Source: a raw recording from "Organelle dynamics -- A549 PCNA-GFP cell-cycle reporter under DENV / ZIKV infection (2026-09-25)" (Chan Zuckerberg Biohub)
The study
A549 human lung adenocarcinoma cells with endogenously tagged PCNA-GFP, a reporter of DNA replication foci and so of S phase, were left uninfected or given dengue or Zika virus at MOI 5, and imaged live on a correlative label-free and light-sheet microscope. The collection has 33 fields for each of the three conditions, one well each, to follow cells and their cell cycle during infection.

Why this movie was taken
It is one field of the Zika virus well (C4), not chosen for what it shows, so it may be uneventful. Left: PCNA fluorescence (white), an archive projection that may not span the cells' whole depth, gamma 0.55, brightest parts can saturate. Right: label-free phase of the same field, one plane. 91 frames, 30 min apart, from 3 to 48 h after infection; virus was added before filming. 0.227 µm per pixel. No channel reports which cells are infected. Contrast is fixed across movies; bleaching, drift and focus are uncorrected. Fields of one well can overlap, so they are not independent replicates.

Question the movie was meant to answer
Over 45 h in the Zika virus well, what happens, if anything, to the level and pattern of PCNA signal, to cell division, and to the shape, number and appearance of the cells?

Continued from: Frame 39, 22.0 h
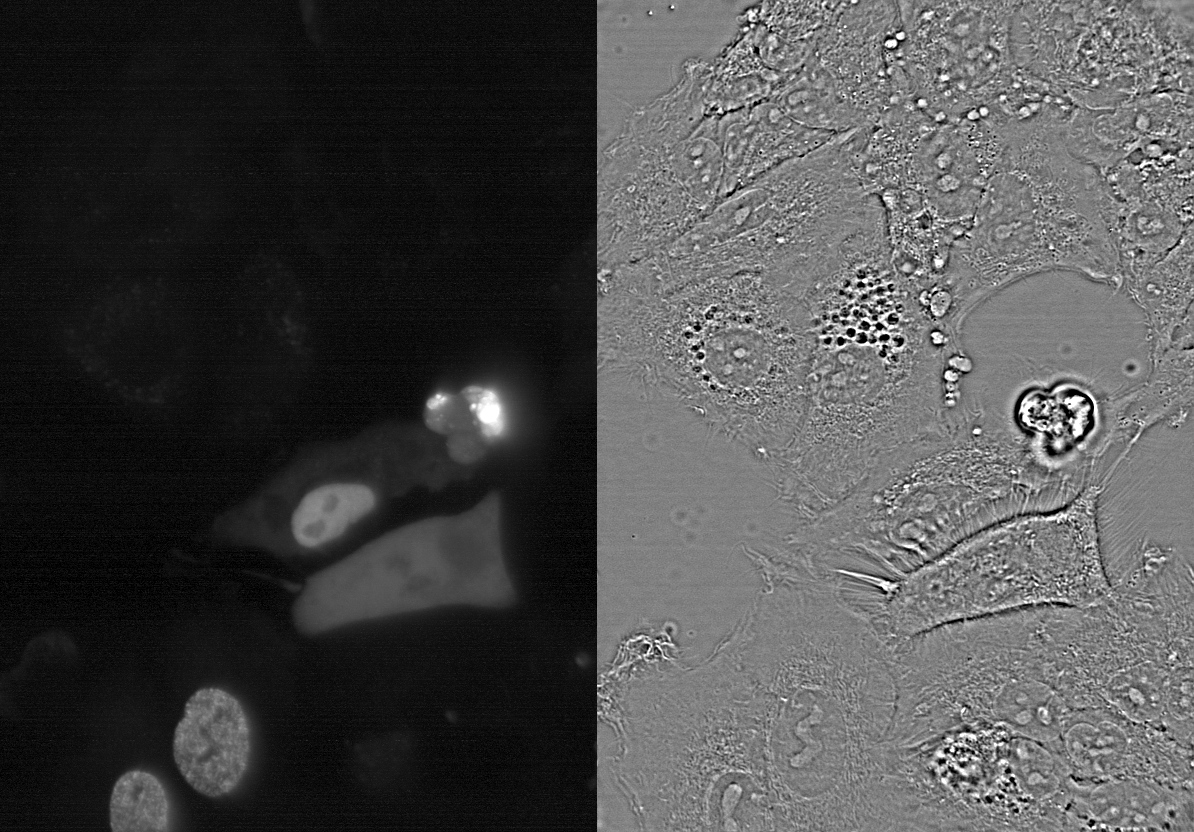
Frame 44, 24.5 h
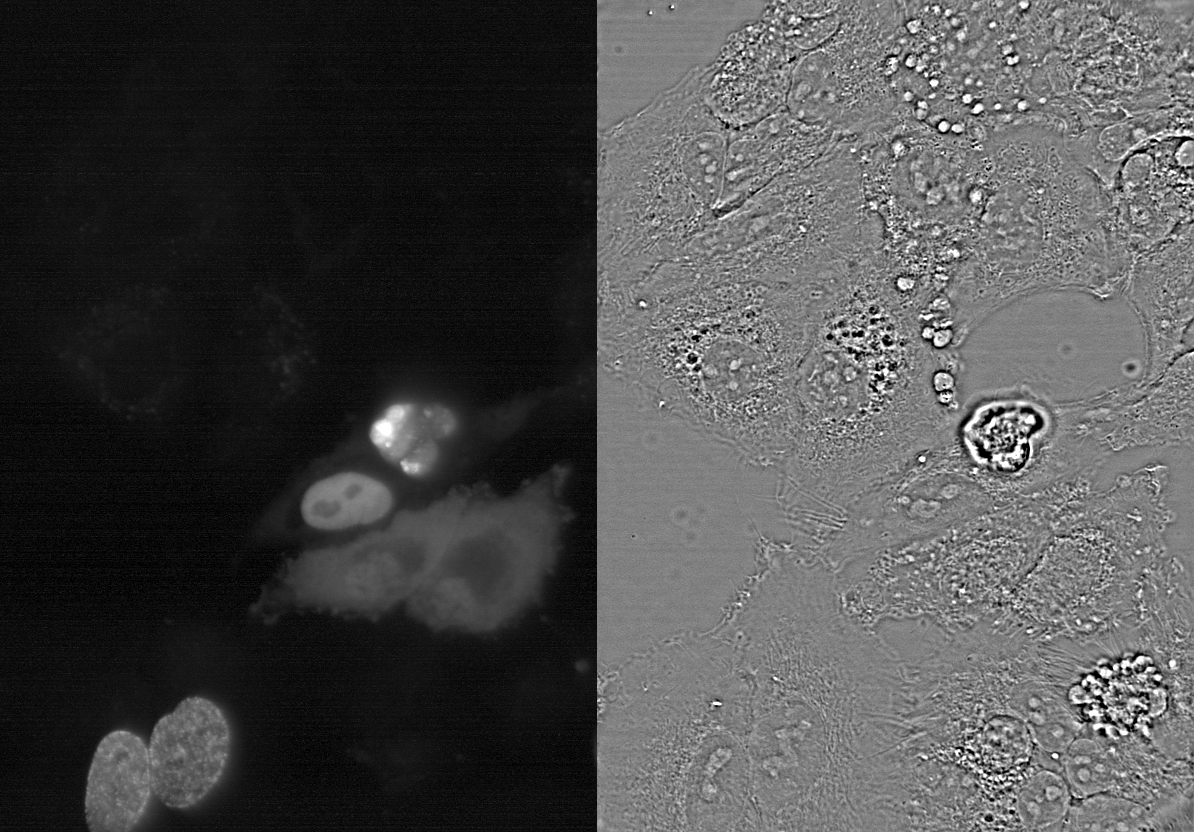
The G2 cell has completed mitosis, so the cautious early-death reading at 22 h can be dropped. By 22.5 h it had rounded, with diffuse PCNA leaving darker bands, probably condensed chromosomes excluding it. It stayed round at 23 h, was two blebbing daughters by 23.5 h and had spread again by 24.5 h. Both daughters have re-formed nuclei, visible as mottled patches where PCNA is just beginning to exceed the cytoplasmic level. Beside each nucleus lies a separate rounded, PCNA-dim area: in the right daughter it is larger than the nucleus, in the left much smaller. Something there is excluding cytosolic PCNA, perhaps packed membranes around the centrosome or a vacuole. Daughters of three divisions in two uninfected fields showed no comparable area, and Zika gathers remodelled ER beside the nucleus in other cells (PMC13517270), but nothing here identifies infection. This cell therefore completed S, G2 and division in the Zika well, whatever its infection status.

Both lower nuclei still replicate after about 9 h, while the even neighbour is unchanged.

Among PCNA-dark cells, the vesicle-packed one near the bottom has respread, arguing against its death, and a neighbour is suddenly blebbing, dividing or dying. The dense droplet cluster in the upper group has loosened.

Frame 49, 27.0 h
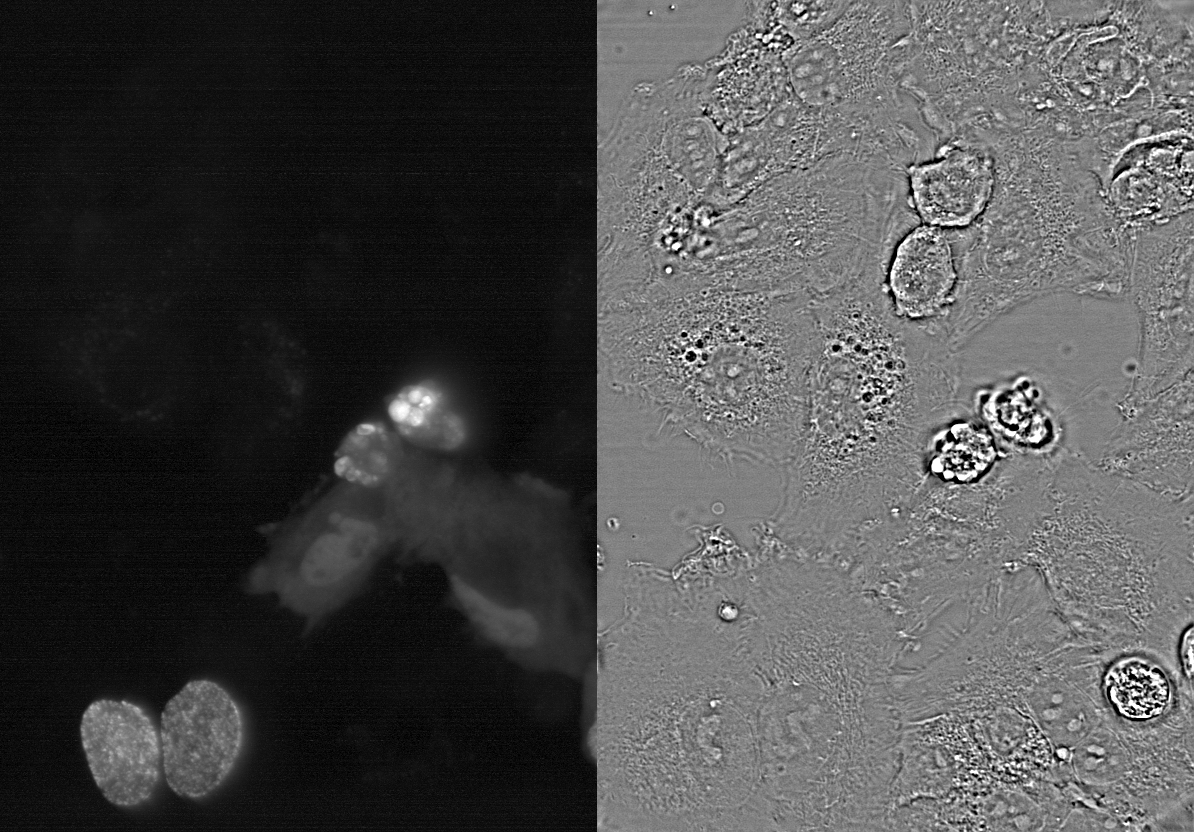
The even-PCNA neighbour died without visibly replicating its DNA in 21.5 h of filming. At 24.5 h it was spread with an intact nucleus; by 25 h it was a blebbing ball with PCNA in globules, which persist at 27 h. That speed and fragmentation indicate apoptosis, this time outside S phase, so a replication fault is not the only route to death here. A viral cause is unproven.

The two daughters are rebuilding interphase nuclei: PCNA has exceeded the cytoplasmic level in both since about 25 h, probably through import, though much remains cytoplasmic. The right nucleus has been squeezed from an oval into a thin crescent along the edge of its rounded PCNA-dim area, which is roughly 15–20 µm across, so that structure probably presses on or confines the nucleus. The left nucleus has a small lobe, possibly a mis-segregated chromosome. Both lower nuclei still hold foci after about 12 h in S.

A PCNA-dark cell beside the gap rounded by 26.5 h and was two daughters by 27 h. The round bodies around it dwindled beforehand, so they were probably vesicles or blebs of a viable cell, not fragments of a dying one. The lower-right blebbing cell is now a compact ball, which favours death.

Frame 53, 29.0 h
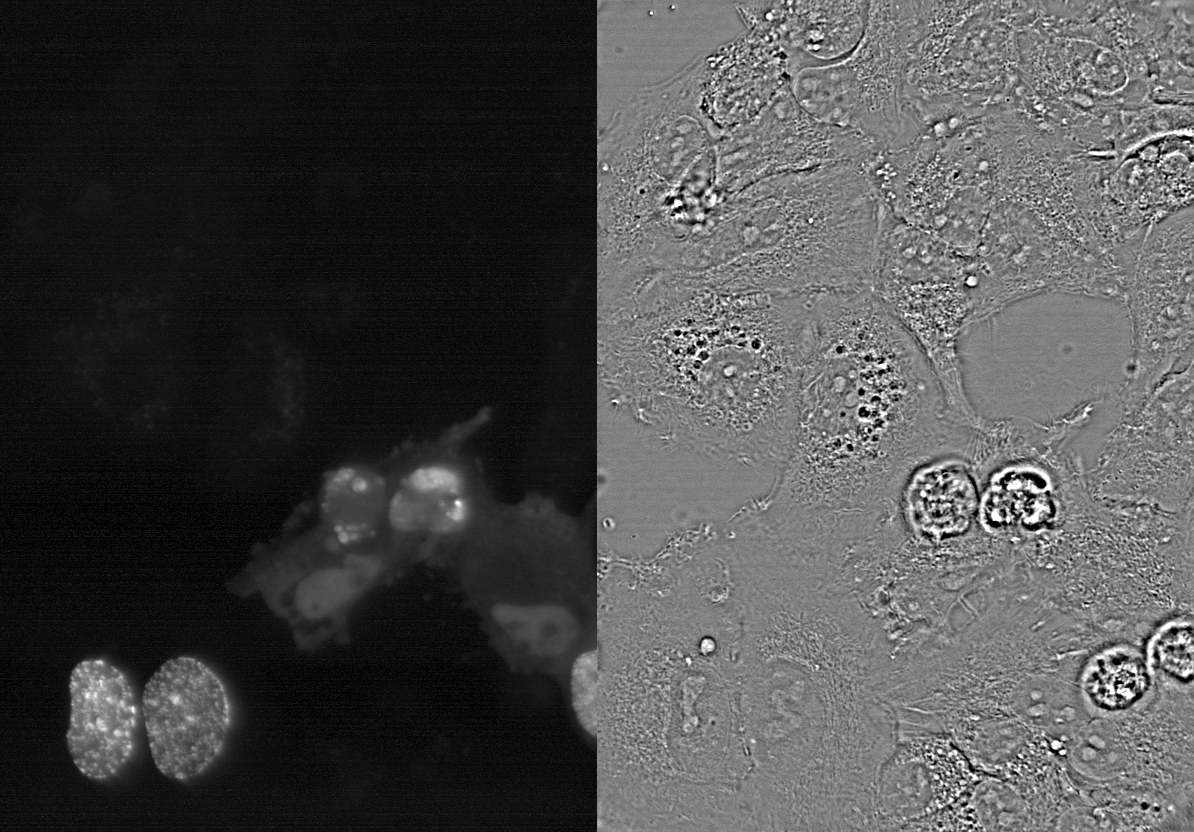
Both lower nuclei are moving into later S phase about 14 h after they began copying DNA. Their fine PCNA foci give way to fewer, brighter clusters and rim foci, most clearly in the left nucleus by 28.5–29 h. This probably marks a shift to late-replicating heterochromatin. S phase is already near the upper end of the roughly 11–15 h seen in an uninfected field, but it is advancing, so forks may be slowed but have not stalled.

The labelled daughters keep even nuclear PCNA, consistent with G1, with much still cytoplasmic. The right nucleus has broadened again at the edge of its PCNA-dim area.

The PCNA-dark pair beside the gap blebbed violently at 27.5 h, then shed or retracted its blebs and was flat by 29 h. The bleb-studded pair at 10.5–12 h behaved the same way after its division, so such blebbing accompanies respreading here and is not by itself a sign of death.

The two apoptotic cells have rounded into smoother balls with PCNA in caps and globules, still uncleared. The lower-right ball remains compact, supporting death; a similar one beside it is unresolved. The droplet-laden cells persist without collapse.

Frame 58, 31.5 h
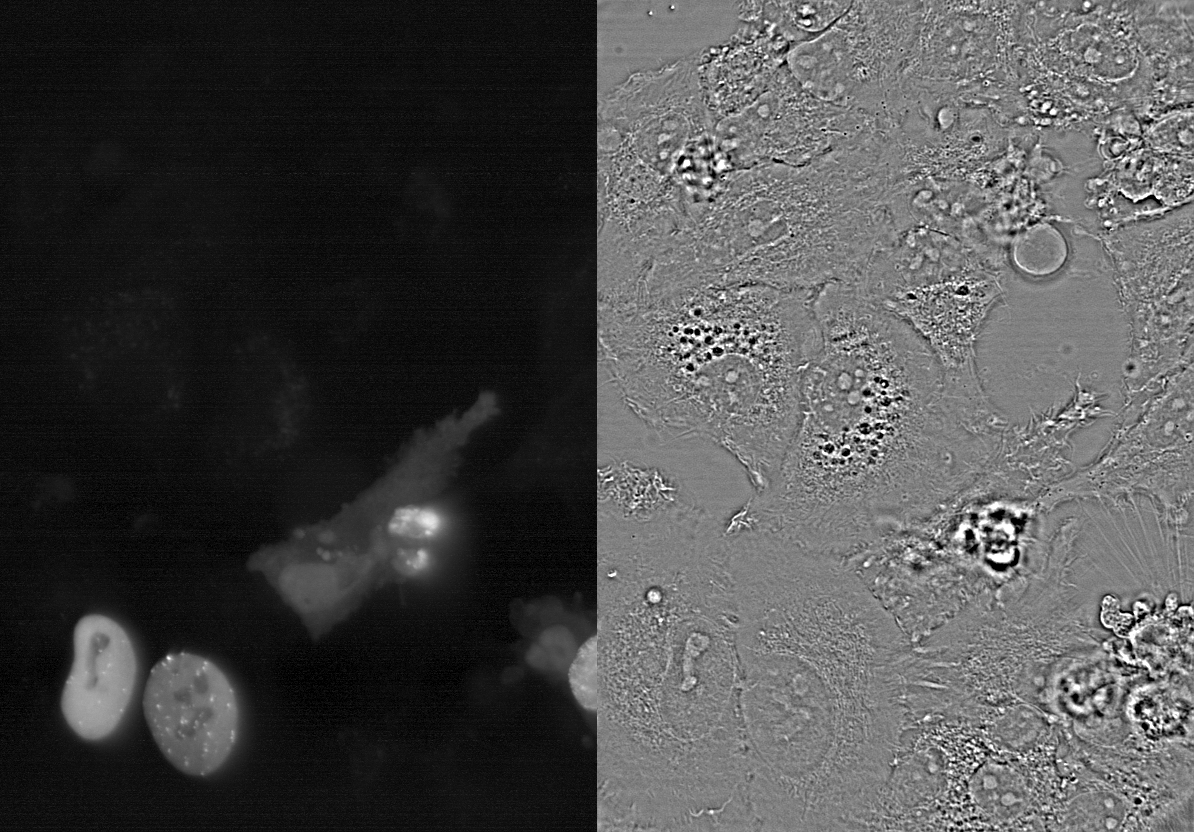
Both lower cells have nearly or fully finished copying their DNA after about 16 h. The left nucleus thinned to fewer, larger foci by 31 h, then became even by 31.5 h with its nucleolar gap clear again. Its neighbour still held many foci at 31 h but now has only small remnants, so most of its clamps came off within 30 min. S phase was slow but completed, as in the cell that later divided.

Death is spreading among other cells. The right labelled daughter, only about 8 h after division, has contracted into a blebbing mass on retraction fibres, too soon for another mitosis and probably apoptotic; its sister remains spread. A PCNA-dark cell above the gap contracted by 30.5 h, blebbed, and now bears a smooth balloon, suggesting membrane failure.

The left apoptotic ball swelled, then vanished by 31 h, leaving a few PCNA grains: probably secondary necrosis, though detachment is possible. The droplet-laden cells persist. Zika could contribute to these deaths, but nothing identifies infected cells.

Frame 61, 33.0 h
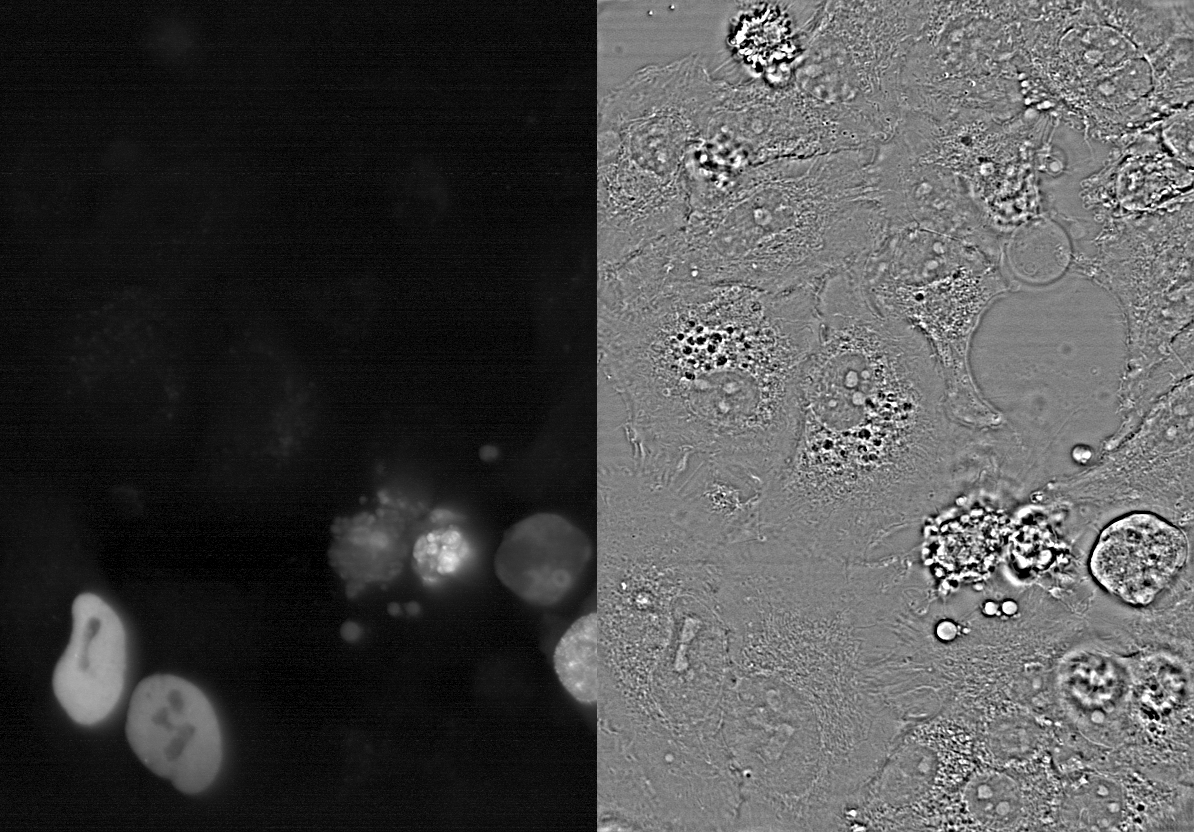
Both labelled daughters are now dying about 9 h after their mother divided, so completing mitosis did not ensure survival. The left daughter was still spread at 31.5 h, but by 32 h it had collapsed into a blebbing mass beside the older apoptotic remnant, and by 33 h it had shed PCNA-containing vesicles, as expected of apoptosis. Its sister lost its blebs and swelled into a smooth, granular ball, probably progressing toward secondary necrosis, although retained PCNA argues against full rupture. The paired timing may reflect damage inherited from the mother, possibly mis-segregation; infection is another possibility.

Both lower cells have entered G2: the right nucleus cleared nearly all its foci by 32 h and the left lost its last spots soon after, leaving even PCNA around nucleolar gaps. A cell at the right edge carries many foci, so DNA replication continues at 33 h.

At the upper edge, a PCNA-dark cell contracted by 32 h into a blebbing ball, dying or dividing. The balloon beside the gap has lost contrast, suggesting its contents are leaking or diluting.

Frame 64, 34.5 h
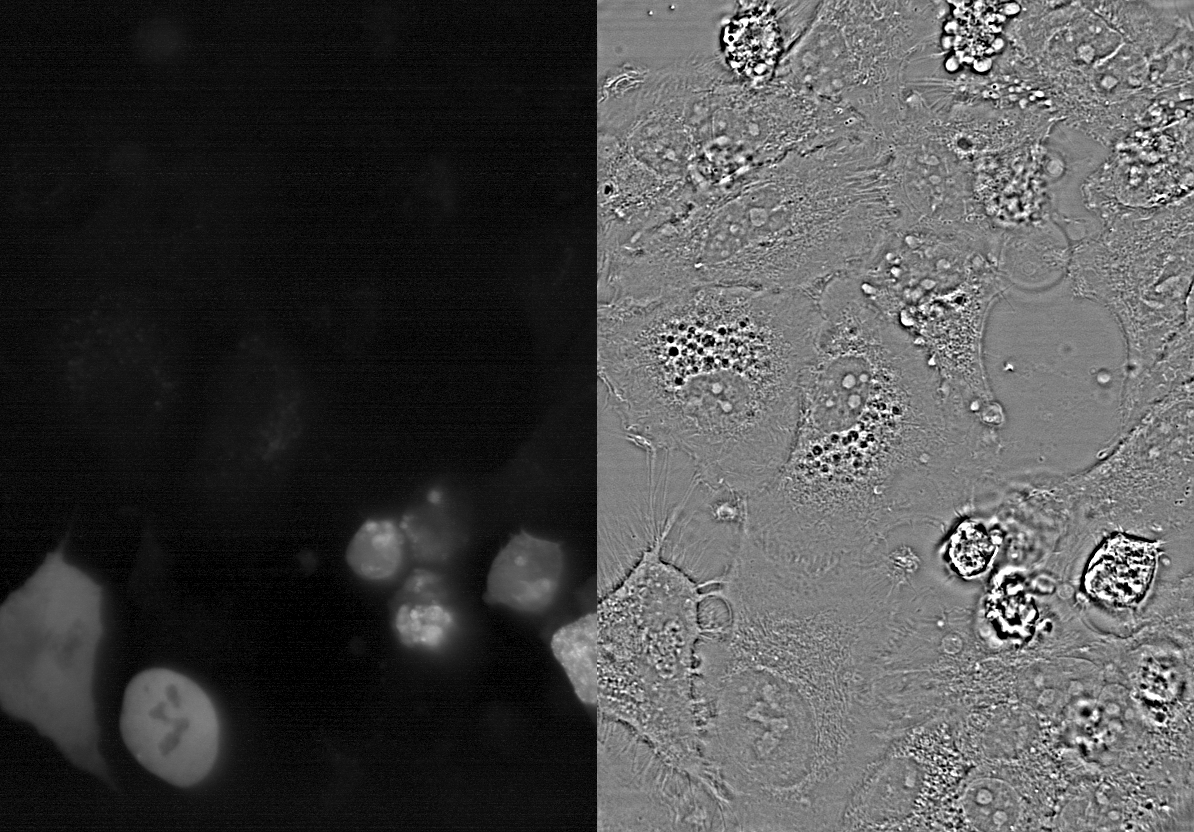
The left G2 cell is probably entering mitosis, about 2.5 h after its last replication foci disappeared. Its nucleus was intact and bright through 33.5–34 h, although its elongated nucleolar gap had separated into two rounder ones. By 34.5 h dim PCNA fills a cell contracting on retraction fibres, as expected if the nuclear envelope has broken down. The earlier mother looked almost identical at 22 h before dividing, but early death remains possible until this cell rounds or divides. Its neighbour still holds even nuclear PCNA, so it remains in G2, and the right-edge cell keeps its foci.

The dying daughters are condensing: the left became a compact ball by 34 h, while its sister shrank and turned angular, which weakens my suggestion of secondary necrosis at 33 h.

Among PCNA-dark cells, the upper-edge ball has not respread after about 2.5 h, favouring death. Another nearby is suddenly blebbing at 34.5 h, and one beside the gap has gained blebs or vesicles; either could be dividing or injured.

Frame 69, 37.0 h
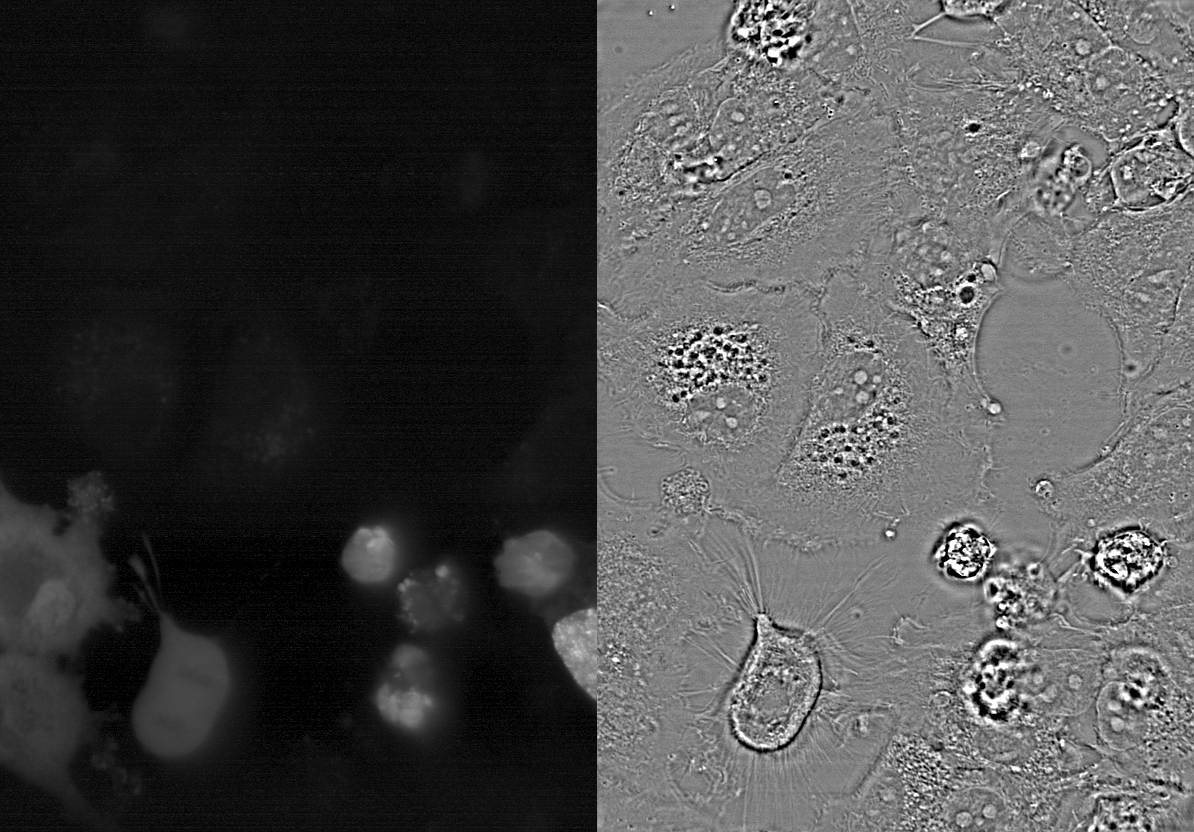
The left G2 cell has divided, so its collapse at 34.5 h was mitotic entry rather than early death. It was round by 35 h, with faint darker bands in its diffuse PCNA that probably mark condensed chromosomes excluding it. By 36 h it was two blebbing daughters, which had spread by 37 h, about as fast as the earlier division. The upper daughter already has a nucleus slightly brighter than its cytoplasm, so PCNA import has begun. A rounded PCNA-dim area lies against this nucleus, as it did in the right daughter of the earlier division.

Its neighbour is also in mitosis, about 5 h after S phase. Its nucleus became indented at 36.5 h, perhaps from microtubules pressing on the envelope before breakdown. By 37 h dim PCNA fills a contracted, slightly elongated cell on retraction fibres, crossed by two separate dark bands. These are probably the two chromosome sets moving apart in anaphase, so breakdown to anaphase took no more than about 30 min.

The right-edge cell keeps its foci. Among PCNA-dark cells, the upper-edge ball still has not respread, and the ballooned cell has shrunk to a small vesicular mass, favouring death. A cell near the upper right has contracted, with its fate open.

